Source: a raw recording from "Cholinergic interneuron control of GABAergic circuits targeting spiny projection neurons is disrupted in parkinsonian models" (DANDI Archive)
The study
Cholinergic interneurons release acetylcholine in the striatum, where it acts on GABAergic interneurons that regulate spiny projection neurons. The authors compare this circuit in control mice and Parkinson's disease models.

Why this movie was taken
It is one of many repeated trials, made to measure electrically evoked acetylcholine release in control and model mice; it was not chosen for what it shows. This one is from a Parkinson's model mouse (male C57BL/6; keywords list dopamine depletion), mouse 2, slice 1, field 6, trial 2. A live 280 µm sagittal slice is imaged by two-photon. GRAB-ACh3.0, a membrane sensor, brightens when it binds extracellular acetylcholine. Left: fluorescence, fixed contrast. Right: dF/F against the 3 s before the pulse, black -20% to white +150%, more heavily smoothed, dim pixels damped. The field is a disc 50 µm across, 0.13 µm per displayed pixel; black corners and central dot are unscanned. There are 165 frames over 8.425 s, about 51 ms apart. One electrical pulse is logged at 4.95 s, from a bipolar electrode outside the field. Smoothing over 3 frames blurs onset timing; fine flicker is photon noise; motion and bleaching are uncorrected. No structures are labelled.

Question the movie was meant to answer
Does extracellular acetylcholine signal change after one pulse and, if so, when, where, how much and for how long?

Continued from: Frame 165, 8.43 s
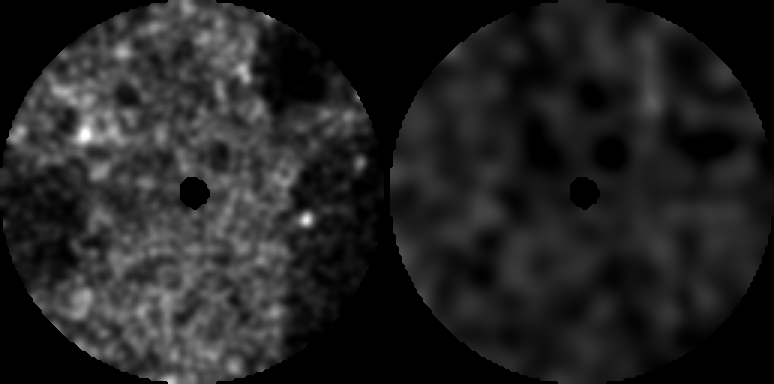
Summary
Striatal cholinergic interneurons supply this neuropil through dense axons. GRAB-ACh3.0 on local membranes reports the acetylcholine they release, which acetylcholinesterase and diffusion then remove. From 0 to 4.83 s the tissue was at rest, with no sustained or synchronous release, although weak asynchronous release could hide in the noise; the sensor dimmed by about 5% in the first 2 s, probably by bleaching. A rise appeared at 4.88-4.93 s, first around the field's centre; its slight lead over the logged pulse at 4.95 s fits frame smoothing and scan time. By 5.03 s, dF/F reached about 57% across the sensor-bearing neuropil and 62% near the centre. The centre-first onset recurs as a concentric pattern in other mice of this study, so scan order explains it better than a spreading wave, and near-synchronous release from many axonal sites remains the best reading. Decline had begun near the centre by 5.09 s, passed half at about 5.28 s, reached roughly 10% dF/F by 5.65 s and was within noise of baseline by 5.96 s. The axons showed no second synchronous release through 8.43 s. The decay probably combines transmitter removal with sensor unbinding, so free acetylcholine likely fell sooner than the signal.

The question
Yes: one pulse is followed by a single, transient rise in extracellular acetylcholine signal. Stable neuropil at 4.67 s, growth from 4.88 to 5.03 s and decay from 5.09 to 5.96 s show it. The peak is roughly 60% dF/F within about 0.1 s of the pulse; half is lost about 0.25 s later, and recovery takes about 1 s. It spans nearly all sensor-bearing neuropil; weaker signal in the soma-like gap and dim edges does not prove less acetylcholine there. The movie answers clearly for this trial, but only partly for exact onset and release sites. Two control recordings from the same study also show one brief transient, smaller (about 11% and 37%) and with a time constant near 0.2 s, while three other model recordings peak between 36% and 132%. Those fields, electrode distances and sensor levels are not matched, so this cannot show a disease effect.

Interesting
1. The decay resembles one exponential, with a time constant near 0.3 s and no slow tail. Sensor unbinding alone probably does not set this pace, because the same sensor fades nearer 0.2 s in some other recordings of the study, and in other striatal slices inhibiting acetylcholinesterase prolongs the signal (PMC13449880). A model of striatal release gives diffusion the larger part close to release sites (PMC8878708). I am fairly sure of the shape and unsure how the causes divide. Partial acetylcholinesterase inhibition, compared with the sensor's off-rate measured separately, would test it.

2. No clear undershoot or rebound follows recovery; the average ends about 2% below zero, which slow bleaching can explain. Any pause in cholinergic firing may be brief and masked, or tonic acetylcholine may be too low to reveal it. I am fairly sure no large dip occurred, but not that firing continued. Cell-attached recordings during averaged trials would test this; scopolamine, which should block this muscarinic-based sensor, would reveal its acetylcholine-free level.

3. The rim below the soma-like gap responded about 1.4-1.5 times as strongly as the neuropil around it from 4.98 to 5.24 s, near 95% dF/F at its brightest point, and faded nearly in parallel. The excess outlasts the smoothing and exceeds noise and the small tissue shift after the pulse, so I am fairly sure it is real in this trial. The pattern of stronger and weaker patches across the neuropil also repeats between frames that share no data, and neuropil at the upper margin is as strong, so perisomatic release need not be special. Denser release sites or a more responsive share of the local fluorescence could cause it; confidence in either is low. Averaging repeated trials and labelling cholinergic axons and the putative soma would test it.

